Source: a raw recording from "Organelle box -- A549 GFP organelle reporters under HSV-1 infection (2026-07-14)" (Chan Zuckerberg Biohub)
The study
Live A549 human lung adenocarcinoma cells, each well carrying one GFP-tagged organelle marker, are left uninfected or infected with mCherry-tagged herpes simplex virus 1 (MOI 3) and imaged on a spinning-disk confocal every 3 h.

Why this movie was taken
It is one field of an uninfected control, well B5, in a collection made to compare organelles with and without infection; 18 control and 32 infected fields were filmed with this marker. It was not chosen for what it shows. Top left: GFP-tagged PNPLA2, a marker for lipid droplets, as a maximum projection that may not span the whole cell depth. Top right: label-free phase, one plane. Bottom left: the virus's mCherry channel, one plane; no virus was added here. Bottom right: Hoechst (DNA), one plane. Seven frames, at 0, 3, 6, 9, 12, 15 and 18 h after virus was added to the infected wells; 0.351 µm per pixel. Fluorescence is shown at gamma 0.7 with fixed contrast, and the brightest parts can saturate. Bleaching, drift and focus are not corrected. Cells can move, divide or detach unseen between frames.

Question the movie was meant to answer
How, if at all, do the PNPLA2 signal, cell shape and nuclei change over 18 h without infection?

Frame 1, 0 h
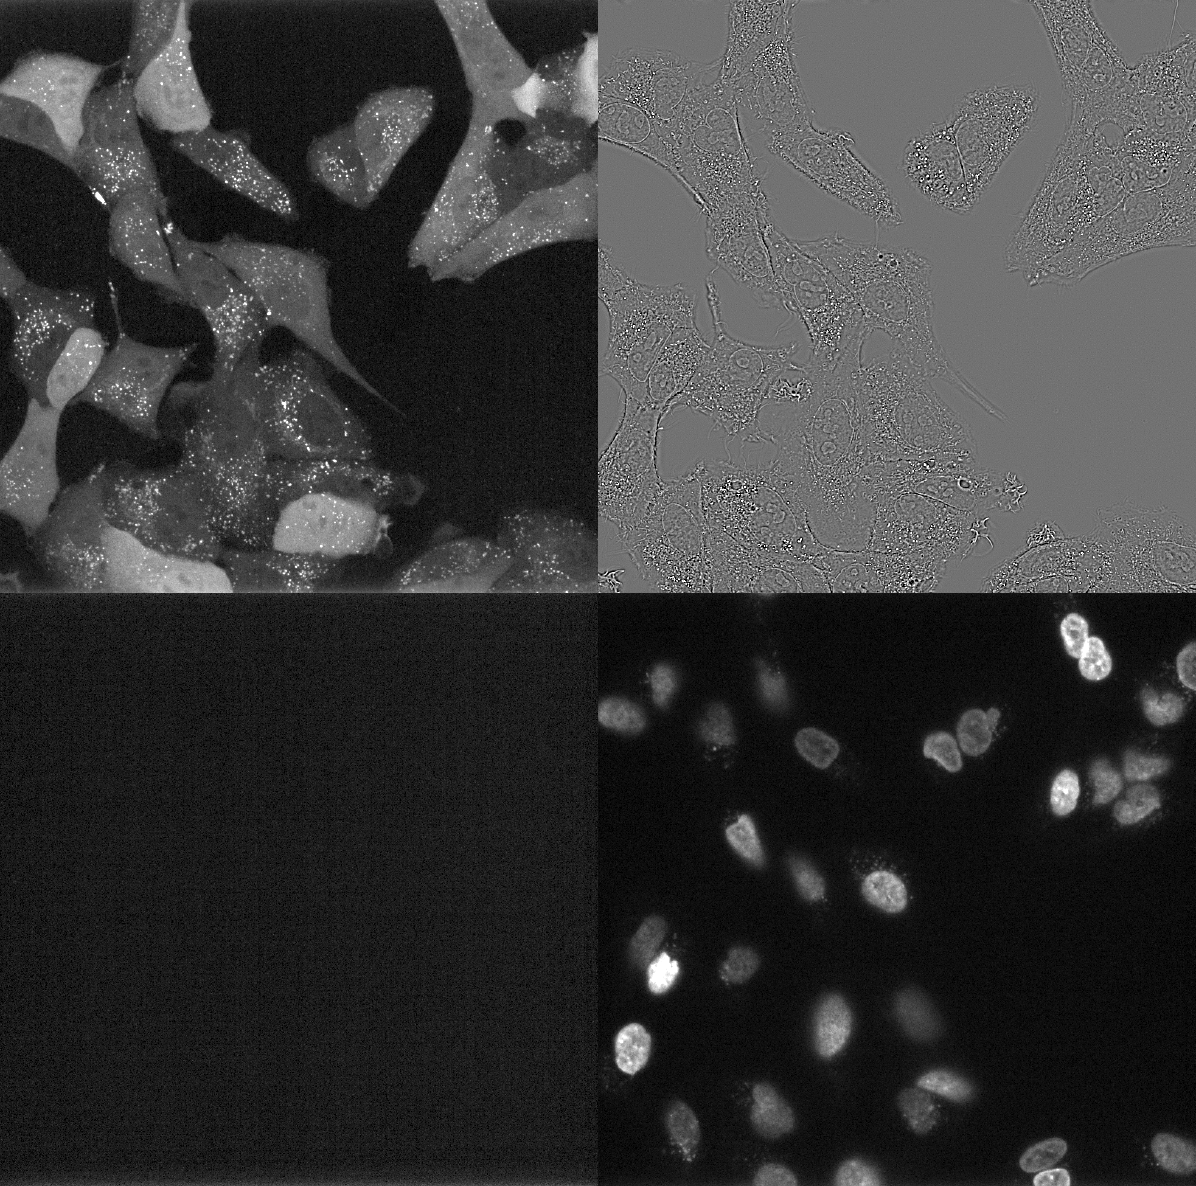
These A549 lung adenocarcinoma cells are storing neutral fat in lipid droplets, and GFP-tagged PNPLA2 marks the droplet-associated lipase. PNPLA2 (ATGL) is known to cut the first fatty acid from triglyceride at the droplet surface, feeding membrane synthesis and mitochondrial oxidation; its activity depends on partners such as ABHD5, so GFP reports where the enzyme is, not how fast it works. This control asks how much droplets, shape and nuclei drift without virus, as a baseline for HSV-1 infection.

At 0 h most cells hold many small PNPLA2 puncta, often clustered near the nucleus, over a dimmer diffuse pool. A few cells instead glow almost evenly with few visible puncta, probably because they express more tagged protein than their droplets can bind, though fewer droplets would look similar. The cells are well spread in subconfluent islands, some drawn into long tails beside open substrate, as expected of adherent, potentially motile cells. Most nuclei are smooth interphase ovals. One carries a small lobe, and one small, very bright nucleus sits in a compact cell, perhaps condensed chromatin or simply stronger dye uptake. Faint perinuclear Hoechst specks may be mitochondrial DNA or dye in lysosomes. The mCherry channel shows no viral signal, as expected.

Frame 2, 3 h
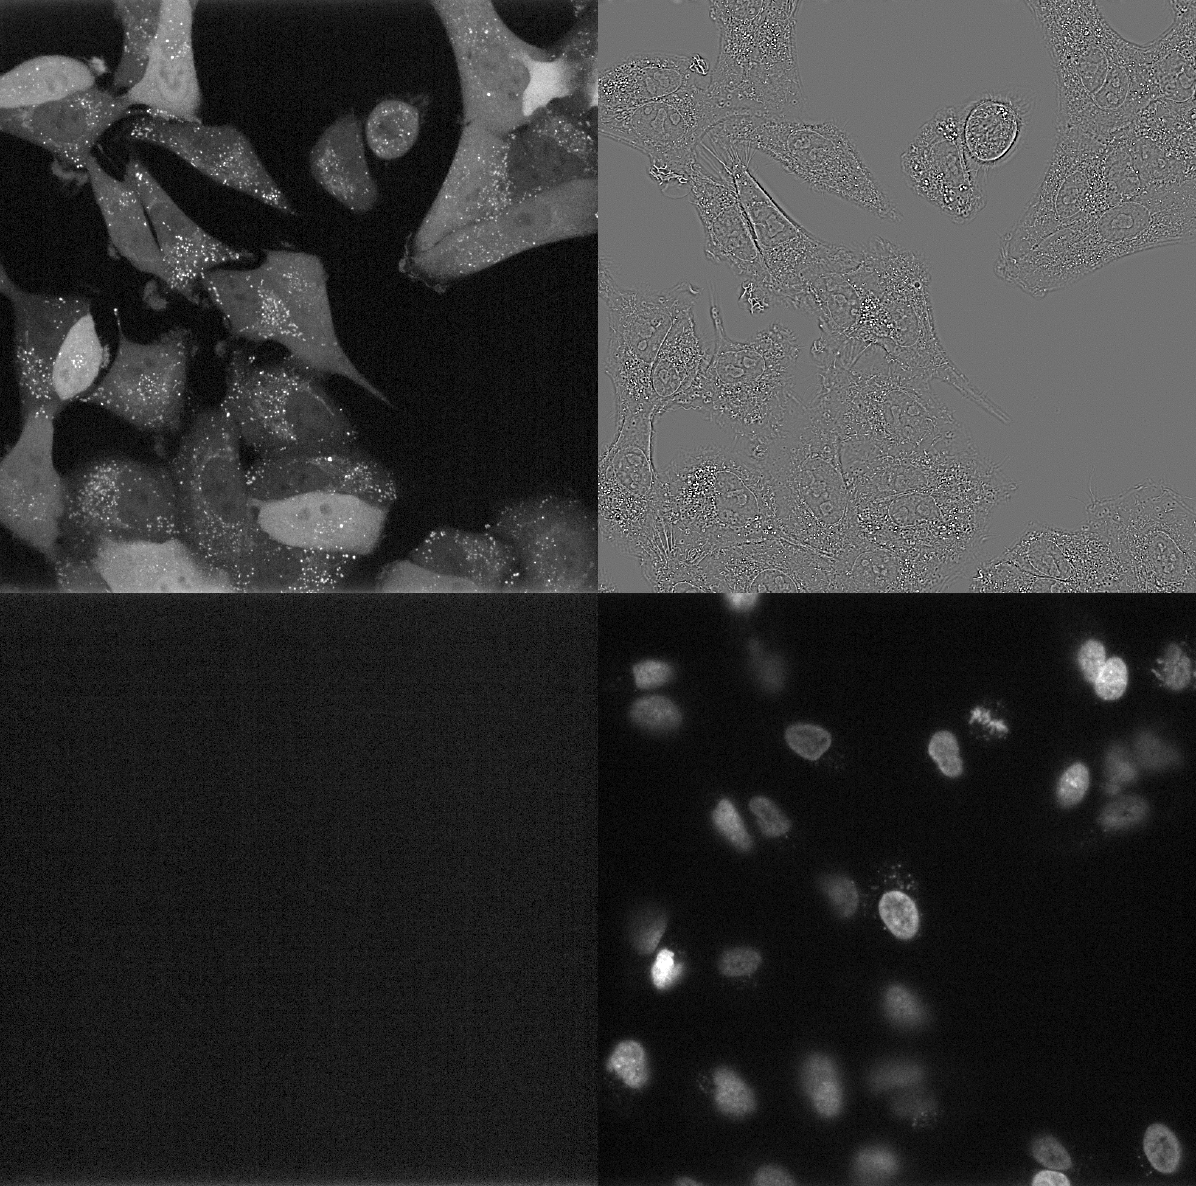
One cell of the isolated pair has entered mitosis, so this uninfected culture is still cycling. It has pulled in its edges and become a phase-bright-rimmed sphere, while its chromosomes form a ragged bar consistent with late prometaphase or metaphase. Judging by position, this is the cell whose nucleus carried a lobe at 0 h, so the lobe did not block mitotic entry. Known mitotic rounding works by loosening adhesions and raising cortical tension, making room for the spindle. PNPLA2 puncta persist in the rounded cell, suggesting its droplets survive and may be shared between daughters; its partner stays spread in interphase.

Elsewhere, cells in the left-hand island have shifted and gaps have opened between them, consistent with migration. Most cells keep their PNPLA2 puncta and the evenly bright cells stay bright, so there is no clear culture-wide change in PNPLA2 distribution. The small bright nucleus remains compact in an attached cell three hours later, making ordinary mitosis an unlikely explanation.

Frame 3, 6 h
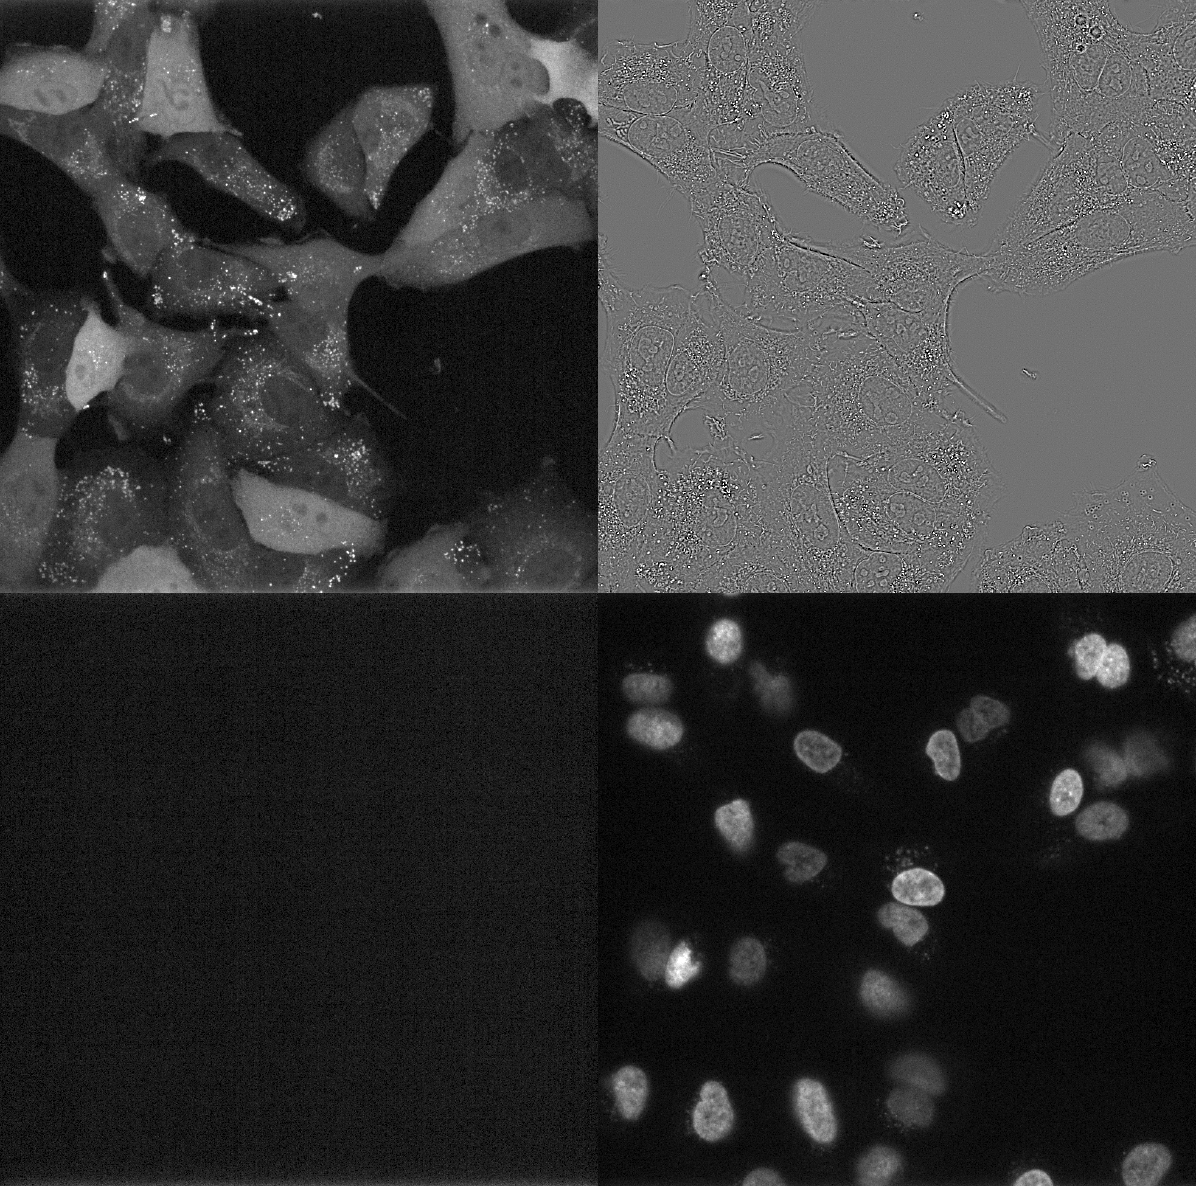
The dividing cell of the isolated pair has left mitosis and respread against its partner, its chromosomes back in interphase-like chromatin. Yet only two cell bodies are clear in this pair, and the respread one holds two overlapping nuclei, with a faint line between them. Its chromosomes therefore probably segregated, but the cell may have failed to split; two daughters with a hidden border remain possible. Its PNPLA2 puncta survived, but the droplet sharing I suggested at 3 h is not established.

The two islands have now joined: the tailed cell and a neighbour across the gap have extended toward each other until they touch. As the tailed cell's nucleus moves about 11 µm away from its tail, the tail has thinned to a fibre, probably a retraction fibre still held by adhesions. A puncta-rich neighbour from the same island is replacing it there. Its dimmer nucleus has moved about 25 µm along the tailed cell's flank and now lies beside that cell's nucleus, with its droplets near the base of the fibre.

Some cells now carry puncta in brighter clumps at their margins or tips, perhaps droplets repositioned as cells change shape. Total lipid need not have changed. Evenly bright cells persist, and the compact bright nucleus remains in an attached cell.

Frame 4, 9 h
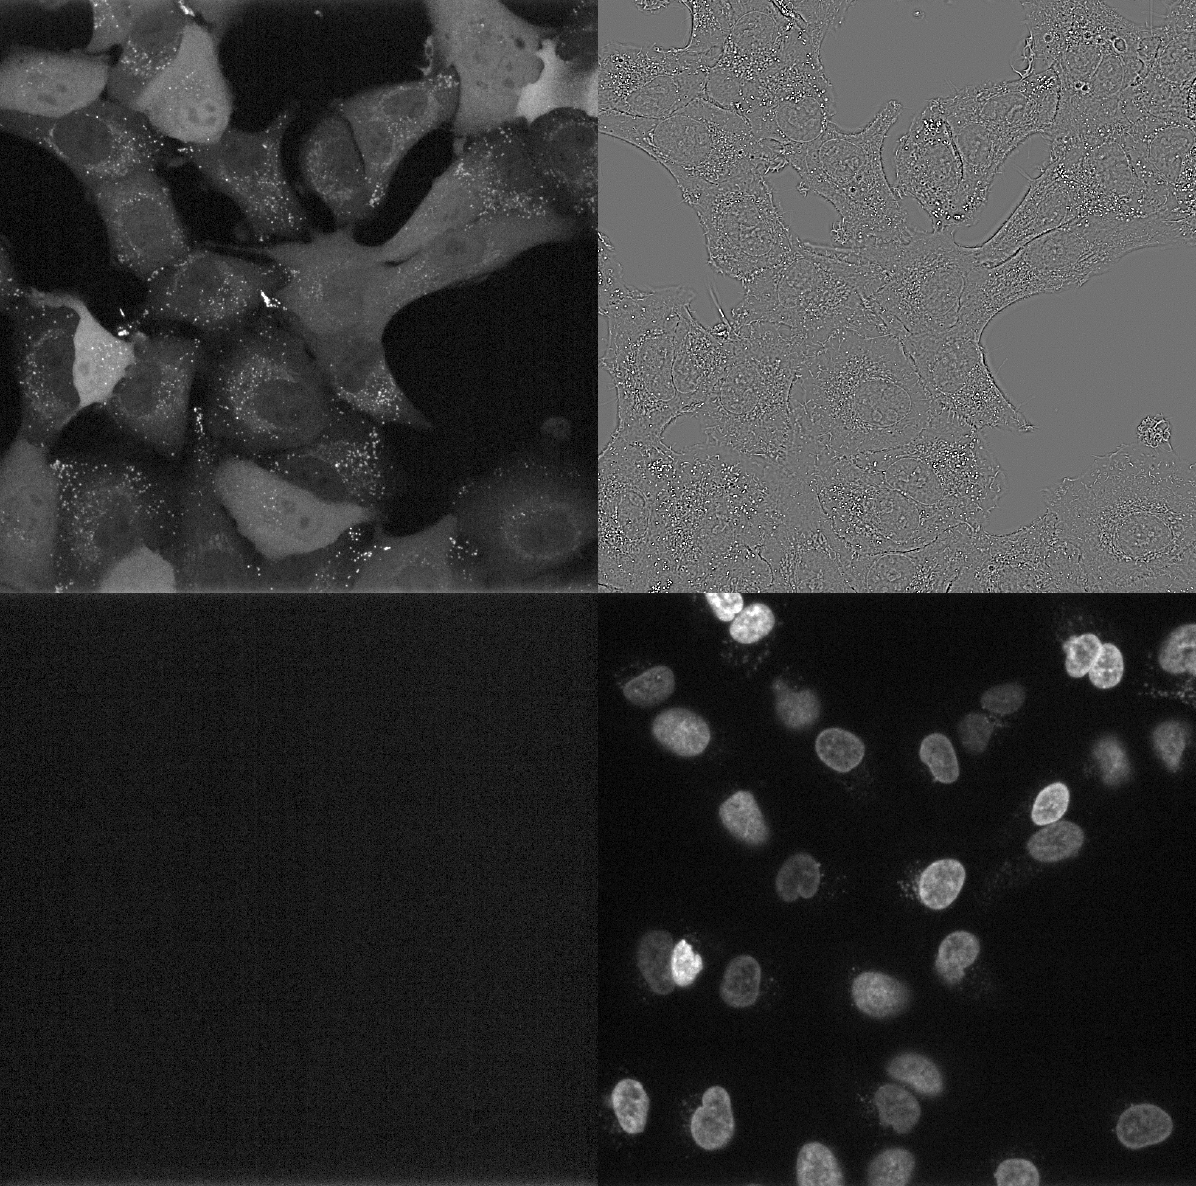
The cells are now mainly migrating, and the junction between the islands has become a broad bridge. The formerly tailed cell, with the brighter nucleus, now forms part of this bridge. Its puncta-rich neighbour has overtaken it at the free edge: that neighbour's nucleus has moved about 22 µm toward the open substrate, and its wide, droplet-bearing lobe covers the track of the thin fibre and reaches about 8 µm past the old tip. A fibre left by one cell may therefore have guided another, probably through remaining adhesions and new actin-driven protrusion, though simple advance into free space would look the same.

The respread mitotic cell's two nuclei have moved apart within one PNPLA2-positive body. With no clear border between them, failed cytokinesis fits better than mitotic slippage, though two tightly apposed daughters remain possible.

Several cells have lost the bright PNPLA2 clumps at their tips and keep finer, scattered puncta. Across the field, bright puncta are about half as dense per cell area as at 0 h, while the diffuse pool has dimmed by about a fifth. Droplets may have dispersed or shrunk, but bleaching could dim both pools, so lipolysis cannot be inferred. The cell with the compact bright nucleus has extended processes, so it is probably not dying.

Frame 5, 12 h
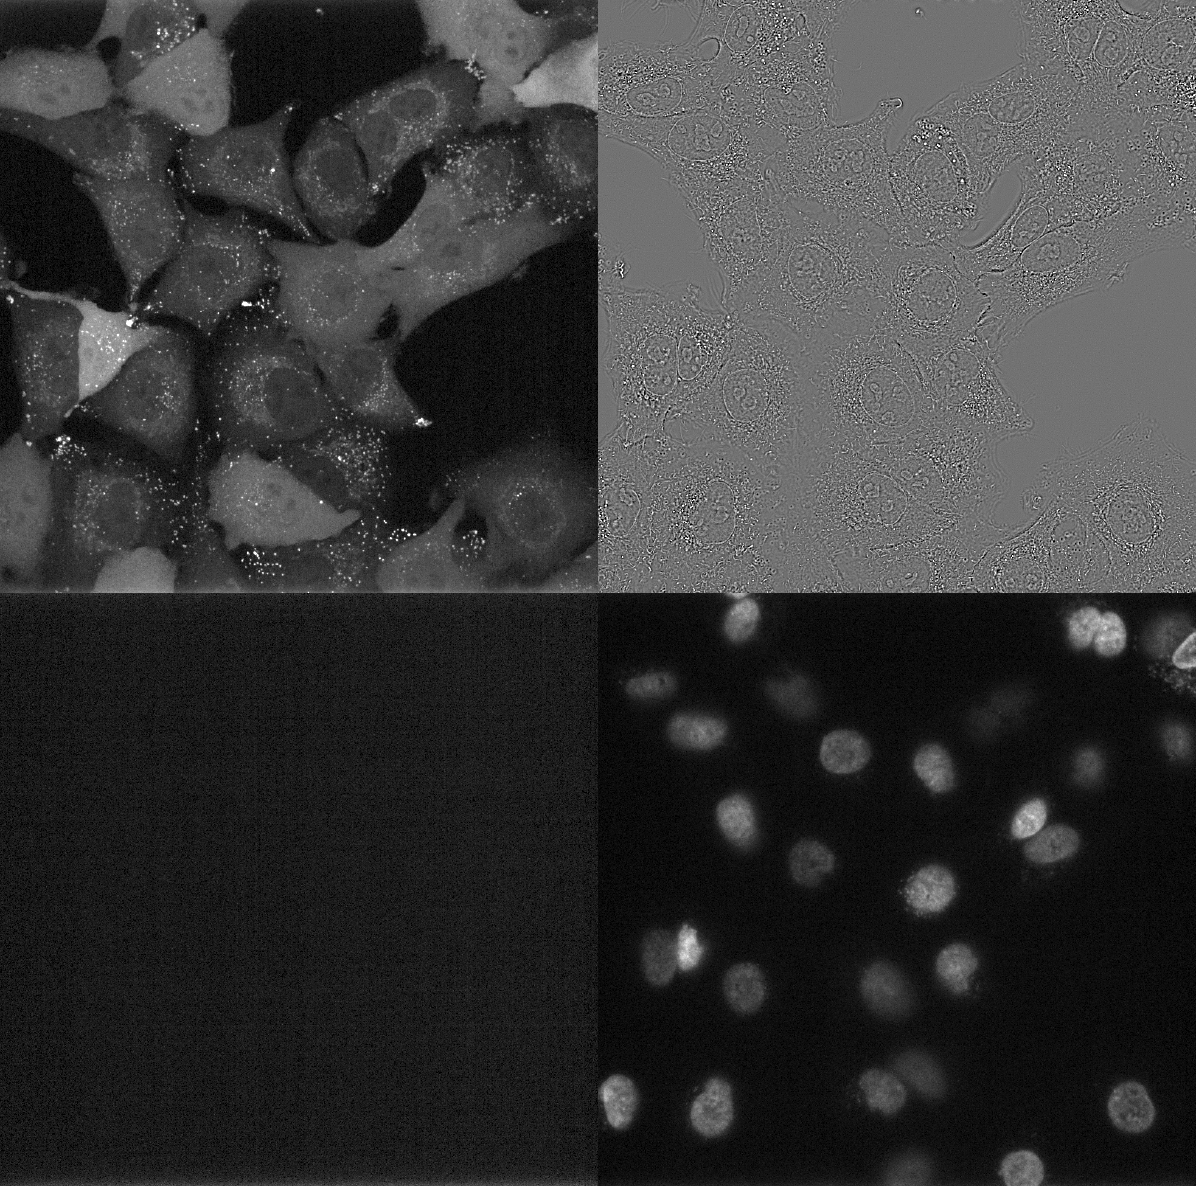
These uninfected cells are now mainly reshaping within a joined sheet. The puncta-rich cell that took over the free edge has almost stopped advancing: its leading tip is still in place and now holds a bright PNPLA2 clump, its nucleus has moved only about 4 µm, and a small gap has opened behind it where it meets its neighbours. Its advance may be limited by strong adhesion at the tip or pull from attached cells. Elsewhere, a neighbour has extended a thin process along the mitotic pair, narrowing the gap.

The post-mitotic cell still shows two nuclear shadows within one continuous PNPLA2-positive body. Six hours after respreading was first seen, this strengthens failed cytokinesis over two apposed daughters.

PNPLA2 puncta look brighter again across much of the field, including in one evenly bright cell near the lower edge that already carried puncta at 3 and 6 h. The cell need not have gained droplets: its puncta stand out partly because its diffuse pool is much dimmer than at 0 h, and a shift in captured depth could brighten puncta everywhere. Hoechst is dimmer and blurrier, consistent with defocus rather than DNA loss. The compact bright nucleus looks narrower in this blurred plane, but its cell stays attached.

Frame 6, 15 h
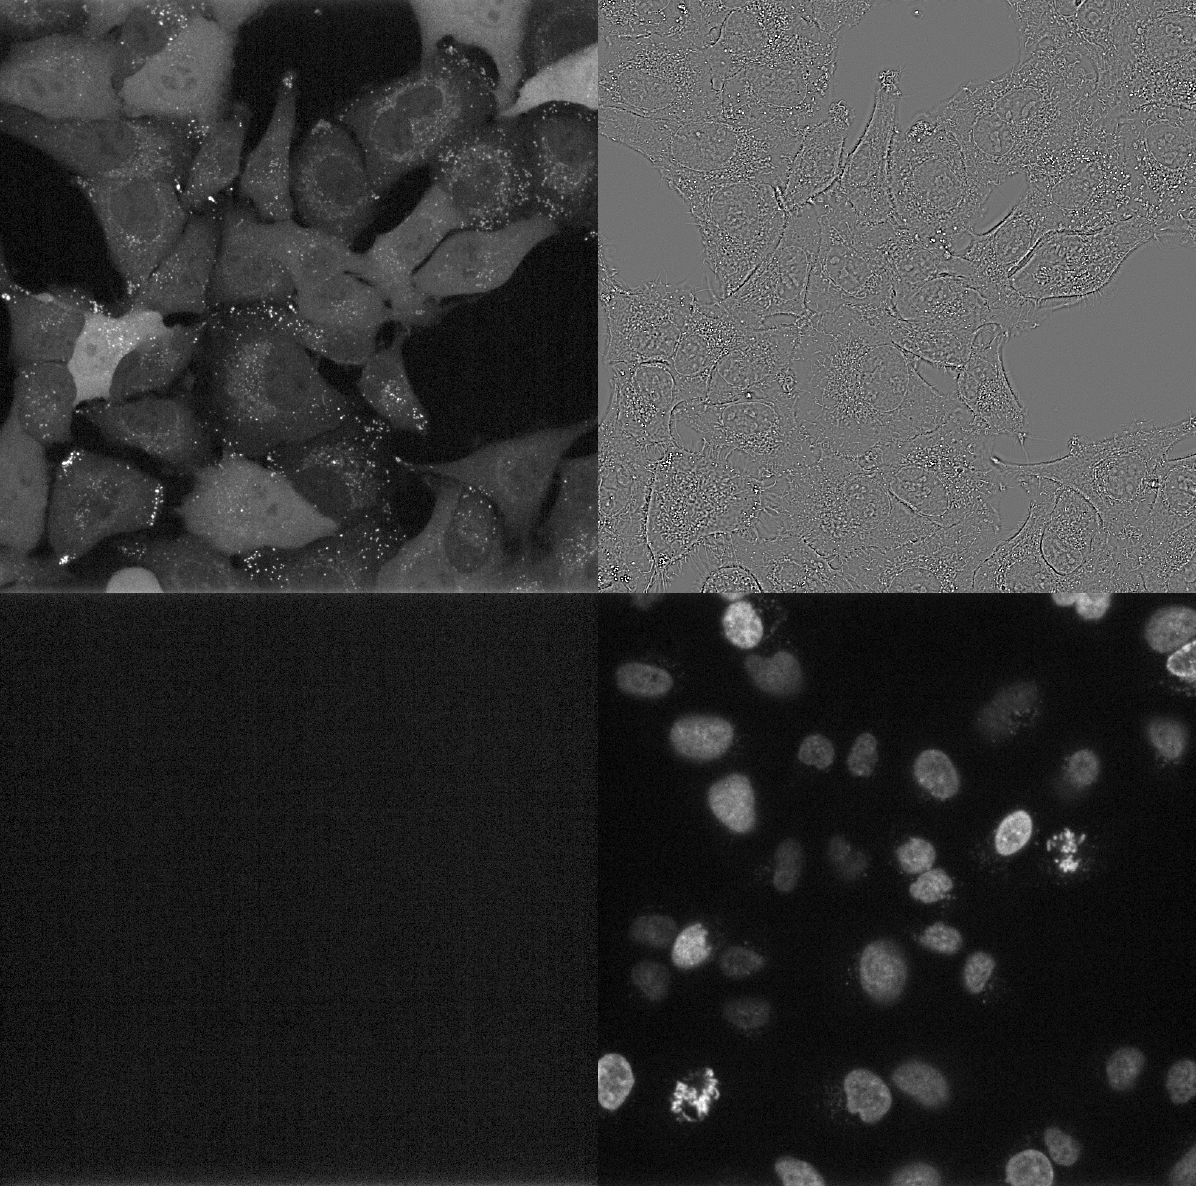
A burst of cell division is under way, so this uninfected culture is strongly proliferating. Six interphase nuclei present at 12 h, and possibly a seventh at the lower right, have been replaced by pairs of smaller nuclei, probably daughters whose divisions occurred unseen. The cell above the centre has clearly become two narrow cells with separate PNPLA2-positive bodies. Two more cells have condensed chromatin in separate clumps, consistent with late prophase or prometaphase. Neither has rounded up fully, though the lower-left one has sharp edges and PNPLA2 clumps at its margins, perhaps droplets gathered where it is retracting. So many divisions in 3 h suggest chance clustering or partial synchrony, perhaps from plating. Control fields examined in this and another well also gain their largest number of nuclei in this interval, which favours partial synchrony.

The formerly tailed cell and the puncta-rich neighbour that replaced it at the free edge have both probably divided: each nucleus has become two, and one of the neighbour's daughters still holds the leading tip. The neighbour's slowing at 12 h may therefore partly reflect preparation for mitosis, not only adhesion or pull. Puncta persist in many daughters, consistent with droplet inheritance. The compact bright nucleus has widened again, arguing against progressive condensation.

